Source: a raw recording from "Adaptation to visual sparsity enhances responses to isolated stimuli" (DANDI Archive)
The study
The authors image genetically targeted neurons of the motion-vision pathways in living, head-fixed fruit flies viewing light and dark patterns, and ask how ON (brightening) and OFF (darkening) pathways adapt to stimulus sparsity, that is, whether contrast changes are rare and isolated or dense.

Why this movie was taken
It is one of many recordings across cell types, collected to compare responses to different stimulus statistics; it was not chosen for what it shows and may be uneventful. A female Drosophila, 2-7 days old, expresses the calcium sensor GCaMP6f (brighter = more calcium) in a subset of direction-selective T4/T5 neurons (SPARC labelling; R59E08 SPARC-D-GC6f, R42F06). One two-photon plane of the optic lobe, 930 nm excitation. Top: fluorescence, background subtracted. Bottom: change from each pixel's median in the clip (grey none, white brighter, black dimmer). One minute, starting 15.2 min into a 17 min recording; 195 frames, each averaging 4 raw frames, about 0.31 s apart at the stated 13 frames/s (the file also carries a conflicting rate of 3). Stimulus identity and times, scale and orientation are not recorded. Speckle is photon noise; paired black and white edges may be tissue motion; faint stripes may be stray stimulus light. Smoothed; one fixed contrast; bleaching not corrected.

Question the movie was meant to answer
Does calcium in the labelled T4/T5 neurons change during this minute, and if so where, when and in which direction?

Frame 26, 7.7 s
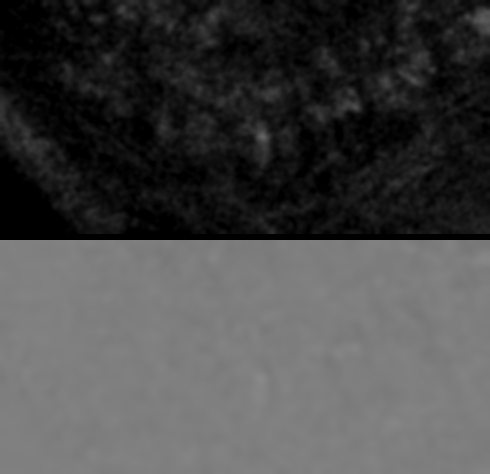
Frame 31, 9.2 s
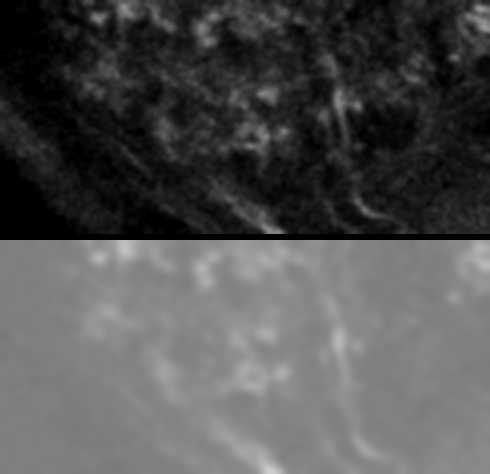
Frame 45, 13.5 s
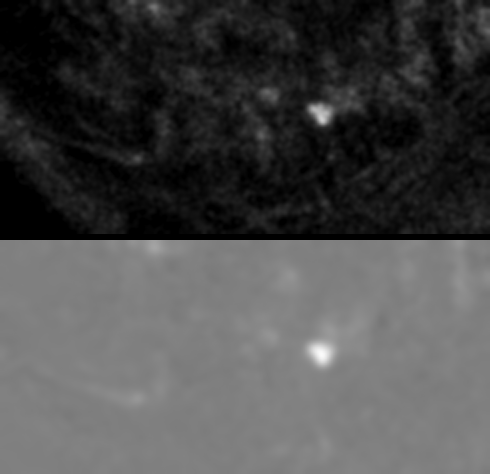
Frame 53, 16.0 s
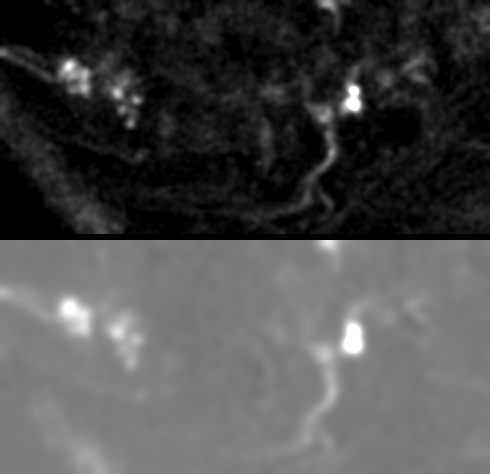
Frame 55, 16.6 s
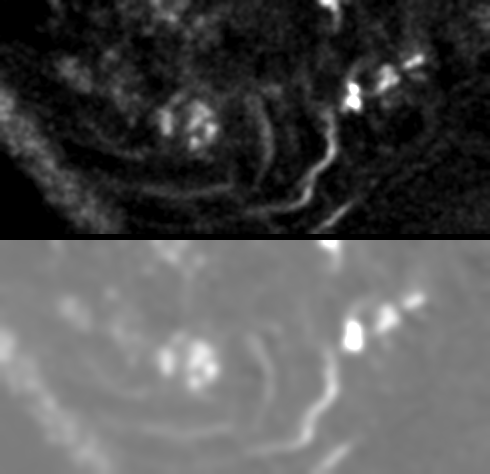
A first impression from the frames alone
The lower arc joins strongly in inward sweeps only; the deep row dominates sweeps toward the margin. Seen: the inward sweeps (about 2-5.5, 15.7-17.5 and 28-29.8 s) light the lower arc strongly, with the deep row in step in at least the first and third. The strong return at 51.7-53.2 s lights the deep row intensely while the lower arc and central clump barely respond; the 39-41 s return also runs mostly above the arc. Established: T4/T5 terminals with different preferred directions occupy different lobula plate layers. Inference: the plane may cut oppositely tuned layers side by side, so activity alone could map direction. The notes assumed intermingled cells. The deep row also responds in inward sweeps, so segregation would be incomplete, or that row may hold dendrites or another layer.

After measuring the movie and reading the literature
One row of fly motion-cell endings favours one direction
In one minute from one fly, a row of motion-detecting nerve endings responded strongly to all three waves travelling one way and weakly to both travelling back, while the rows above it took over in the return waves but were less choosy, which fits a cut through already known direction layers.

T4 and T5 cells send terminals to four stacked lobula-plate layers, each preferring one cardinal direction. The first reader suggested that this plane cuts two oppositely tuned layers: a lower arc active in inward sweeps and a deep row active in outward ones. The decisive tests, a stimulus-locked direction index and a layer marker, cannot be run: the file has no log, each event occurs once, and this is one fly.

The arc half of the observation holds. Three inward sweeps and two outward returns are visible as ordered waves. The arc reaches 691-903 raw units inward and 107-124 outward. It favours inward in 6 of 6 pairings, 60 of 60 bin tests by peak and 50 of 54 by summed signal. Dominance also switches: the arc holds 0.72-0.89 of the arc-plus-middle signal in 3 of 3 inward sweeps and 0.23-0.29 in 2 of 2 outward ones.

The other half is weaker. The deepest row dominates only 1 of 2 returns, at 52 s; at 39 s a middle row does. The middle row prefers outward when compared with the 3 s or 16 s inward sweep (4 of 6 pairings) but shows no peak preference against the broad 29 s sweep, and an inward one by summed signal. The deepest row is outward in 3 of 6 pairings, all with the 52 s event. The arc also responds to a non-sweep event at 9 s.

The return stimulus did not simply miss the arc's visual field. In the first sweep all rows fire together at matching positions, and the return waves cross that range. At 39 s the lower-left band, which I infer to be T4 dendrites in the medulla, fires strongly and in outward order (rho -0.95), though its order is unreadable at 16 s (rho -0.05). Registration does not change the row signs in the two pairs tested, a quiet-window null is empty, and clipping is slight and works against the contrast. Four-frame averaging and smoothing can mix neighbouring rows but not create opposite dominance.

I therefore hold that the arc is direction-tuned (about 0.9) and that oppositely tuned terminals lie beside it (about 0.7). The main rival is that the rows above are mixed tissue and not a clean opposite layer (about 20%). Layer identity, polarity and mechanism are untested. No sibling movie opened could test it (0 of 3).

The result is not new. R42F06-labelled T4/T5 terminals have been mapped into direction-specific regions (PMC5047565), and adjacent opposite layers in 14 flies (PMC8769539). The source paper was not found in PubMed Central; its abstract does not mention layers.

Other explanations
(a) The arc is one direction-tuned layer, but rows above are mixed or weakly selective tissue (several layers cut obliquely, axons, sparse labelling), not a clean opposite layer: about 20%. For: E4 drives mid and deep rows well (345, 442). Against: mid-row waves travel in order during E6 and E7 and exceed the arc 2.5 to 3.4 times.
(b) Return stimulus covered only visual space mapped to the deep row: about 4%. Against: in E1 all rows peak together at matching x, and outward waves cross that x range.
(c) Polarity, speed, width or orientation of the stimulus, not direction, separates the rows: about 6%. For: stimuli unknown, speeds differ (E1 4.7, E7 1.9 frames/100 px), and the mid row depends on which inward sweep is used. Against: arc contrast is the same in 6 of 6 pairings with different speeds and band recruitment.
(d) Motion, focus, saturation, averaging or display: under 2%. The movie averages 4 raw frames (0.31 s), smooths by 1 px and crops one minute. Averaging can blur speed and mix neighbouring rows, and the crop limits each event to one trial; neither can make one row bright and the next dim in opposite sweeps.
(e) Mosaic SPARC labelling or a third, vertically tuned layer explains the inconsistent deepest row: likely, but untested.

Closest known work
NEAREST: PMC5047565 (opened): two-photon map of R42F06 T4/T5 terminals in lobula plate, four regions for four cardinal directions in one plane. Same driver and same kind of map; differs in GCaMP5, gratings, known directions, n = 15, not SPARC.
PMC8769539 (opened): T4/T5 axons, 14 flies; layer A front-to-back and layer B back-to-front, with spread within layers. Same principle; known stimuli.
PMC5582866 (opened): states, citing Maisak et al. 2013 (not opened), layer 1 front-to-back, 2 back-to-front, 3 upward, 4 downward.
PMC6797552 (abstract only): fibre anatomy of the second optic chiasm.
Left as new: nothing general, only an unlabelled single-fly example.

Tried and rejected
All six inward/outward pairings, not just my two chosen ones: arc claim survives, consistent outward preference of the mid row does not. Registered versus raw and peak versus summed: same row signs for E1/E7 and E3/E6. Under summed signal the arc falls to 7/8 and 6/8 bins for E3/E6 and E3/E7. Quiet-window null: empty. Clipping and repeated frames checked. Band firing order as an independent direction readout: works in E6, fails in E3. Sibling and Tm1 movies: no sweep to test. Withdrawn from my first draft: that the mid row is "the consistent opposite partner".

